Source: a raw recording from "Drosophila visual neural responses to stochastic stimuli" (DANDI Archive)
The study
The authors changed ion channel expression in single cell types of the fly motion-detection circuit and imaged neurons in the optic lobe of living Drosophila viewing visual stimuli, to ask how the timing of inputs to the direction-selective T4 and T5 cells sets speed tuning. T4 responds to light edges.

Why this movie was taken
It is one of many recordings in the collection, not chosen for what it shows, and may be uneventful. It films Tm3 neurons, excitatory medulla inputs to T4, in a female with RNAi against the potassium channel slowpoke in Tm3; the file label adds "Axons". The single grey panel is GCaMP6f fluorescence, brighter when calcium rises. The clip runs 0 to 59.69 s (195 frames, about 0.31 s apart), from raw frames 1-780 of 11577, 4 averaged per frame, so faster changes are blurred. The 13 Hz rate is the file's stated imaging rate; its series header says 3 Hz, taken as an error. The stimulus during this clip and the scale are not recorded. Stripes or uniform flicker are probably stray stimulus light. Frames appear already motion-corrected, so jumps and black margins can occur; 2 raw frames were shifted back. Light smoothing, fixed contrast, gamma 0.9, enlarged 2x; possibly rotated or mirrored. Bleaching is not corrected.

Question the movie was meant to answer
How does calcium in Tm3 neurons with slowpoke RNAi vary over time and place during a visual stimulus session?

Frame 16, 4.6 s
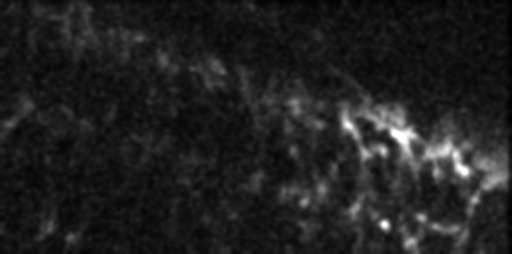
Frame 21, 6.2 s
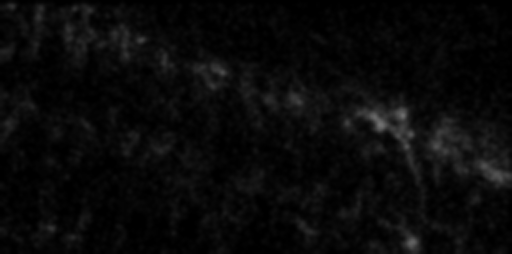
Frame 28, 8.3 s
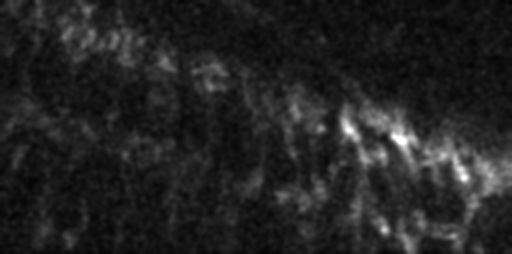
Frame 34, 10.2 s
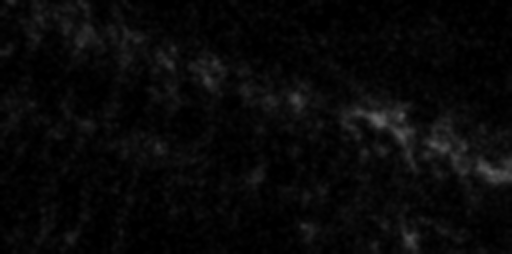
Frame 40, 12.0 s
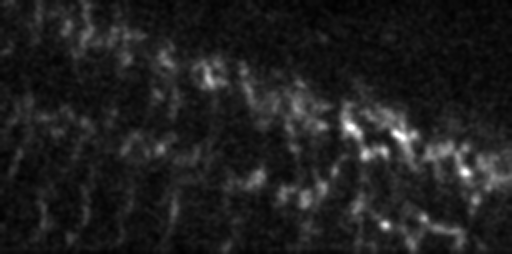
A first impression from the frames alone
Mid-row Tm3 columns respond weakly to probable full-field light but strongly to the travelling fronts. Seen: in the bursts that coincide with background brightening, this cluster and its bridging processes gain little (for example 16.3 and 20.3 s). They become very bright at 42.5 and 52.0 s, when columns activate in sequence and the background stays dark. The responsive end gains in both regimes, so the ratio between regions changes with activity type. Fixed indicator level or fixed gain alone would not readily produce that. Inference: surround inhibition may suppress these columns under full-field light and be relieved for an edge or bar. Other possibilities are local contrast, screen coverage or focus. The first frame, at 0.0 s, also shows a fairly bright dimmer layer, so these processes can respond without a front.

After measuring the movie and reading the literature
Some fly columns prefer moving fronts to flashes
In one fly, a small patch of motion-pathway neurons answered repeated screen-wide brightening only a fifth to a third as strongly as a front of activity crossing the tissue, against about half in the patch to its right, but the far-right edge was also low and the cause is untested.

Three tests that the claim needs could not be run: no stimulus log, no variation of stimulus size, and no second movie with both flashes and fronts (0 of 5). One test came out partly against it: the low ratio is not unique to the mid patch.

Tm3 cells carry brightening signals to T4. From 4 to 30 s the background steps up for about 2 s, seven times, and all columns brighten together, as for a screen-wide flash. Near 42 and 52 s, with little background rise, activity crosses the row in opposite orders. Calling these a flash and a local bar is inference.

What is seen: in the dimmer row at x 224-256, the mid/right ratio is below both fronts in 7 of 7 flashes against each of four right strips; at x 256-288 in 5 to 7 of 7; in the bridge at x 288-320 in 6 to 7 of 7. Flashes 2 to 7 give 0.20 to 0.25 of the front response there, against 0.49 to 0.56 at x 352-448. Matching pixels for front amplitude, removing clipped pixels and a local background leave the difference; the spatial pattern is stable, so focus loss is unlikely.

What goes against it: only 8 of 15 mid-core blocks fall below 0.36, and 4 of 6 far-right blocks do too, with median 0.35. Other bridge strips and the opposite bright arbors fail (2 to 5 of 7 flashes). The patch does respond to flashes, and the first gives 0.44 to 0.53. As 46 of 47 strips prefer fronts to flashes 2 to 7, the patch is the low end of a general pattern.

The cause is untested. Inhibition limiting full-field responses in the ON pathway is known: silencing C2 enlarges Mi1 flash responses, and T4/T5 hardly respond to flashes owing to surround inhibition. This could underlie the general preference but does not single out one patch. The patch is last strongly driven in one front and first in the other and weakens more after flash 1. I favour ordinary receptive fields with stimulus geometry and history, about 55%; screen coverage about 20%; column-specific surround suppression about 15%.

Four-frame averaging preserves the integrals used, and there is no projection; the excerpt leaves only two complete fronts. The claim covers one RNAi fly, not Tm3 in general, and says nothing on slowpoke, since the control clip has no matching stimulus. The source paper could not be opened.

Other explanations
1) Column-specific surround inhibition (~15%). For: general flash/front below 1; mid flash response peaks in the first flash frame and is gone sooner (about 10, 6, 0 against 23, 38, 19 at x 384). Against: mid fronts are also brief; no reason for one patch; far right is also low; stimulus size never varied. The needed test (spot size at equal contrast, or blocking inhibition) cannot be run here. 2) Screen coverage, local contrast or oblique view (~20%). For: patch is a turning point of both fronts. Against: left columns answer flashes at 0.45-1.1 in most dimmer-row strips; low contrast should reduce both stimuli. The stimulus log needed is absent. 3) Indicator, clipping or background subtraction (~8%). For: right bright row clips (17% of ROI pixels ever); dark background is floored, stray-light step differs by about 1 unit between background areas, against about 4 units per frame of mid flash signal in x 224. Against: clipped pixels removed, local background gives 0.18-0.22, bright midDim blob is far above this error. 4) Focus or movement (~2%): pattern r=0.98, small shifts.

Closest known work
PMC13211874 (opened), nearest: Mi1, another T4 input, shows a transient peak then plateau to full-field ON; silencing GABAergic C2 raises the peak; C2/C3 suppress T4 full-field responses. Same: full-field drive limited by inhibition in the ON pathway. Differs: Mi1/T4, no per-column flash/front ratio, no slowpoke RNAi. PMC6845231 (opened): Tm3 calcium rises to 5 s full-field flashes; T4/T5 flash responses nearly absent owing to surround inhibition. Differs: no flash versus local comparison by Tm3 column in the passages read. PMC8371135 (opened): Tm9 centre-surround fields; octopamine agonist lowers full-field OFF responses; other cell and polarity. Arenz 2017 and Freifeld 2013 known by citation only. Left as new: only the uneven flash/front ratio along one Tm3 row, in one fly.

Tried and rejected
Background choice, clipped pixels, peak versus integral, 3/4/6-frame windows, fixed or pre-flash baseline, strips, blocks and hand ROIs, amplitude matching, pattern correlation for focus. Rejected: 'gain little' as a general statement; the opposite bright arbors; bridges other than x 288-320; uniqueness of the mid patch, because far-right blocks are equally low. Processing check: single plane, no projection; four-frame averaging blurs peaks but preserves integrals, so it should not create a regional difference in 4-frame integrals; the excerpt (raw 1-780 of 11577) limits us to two complete fronts and could make a chance or history effect look like a rule; contrast clipping and the floor were checked above. Not runnable: stimulus alignment, size variation, structural marker, replicate.

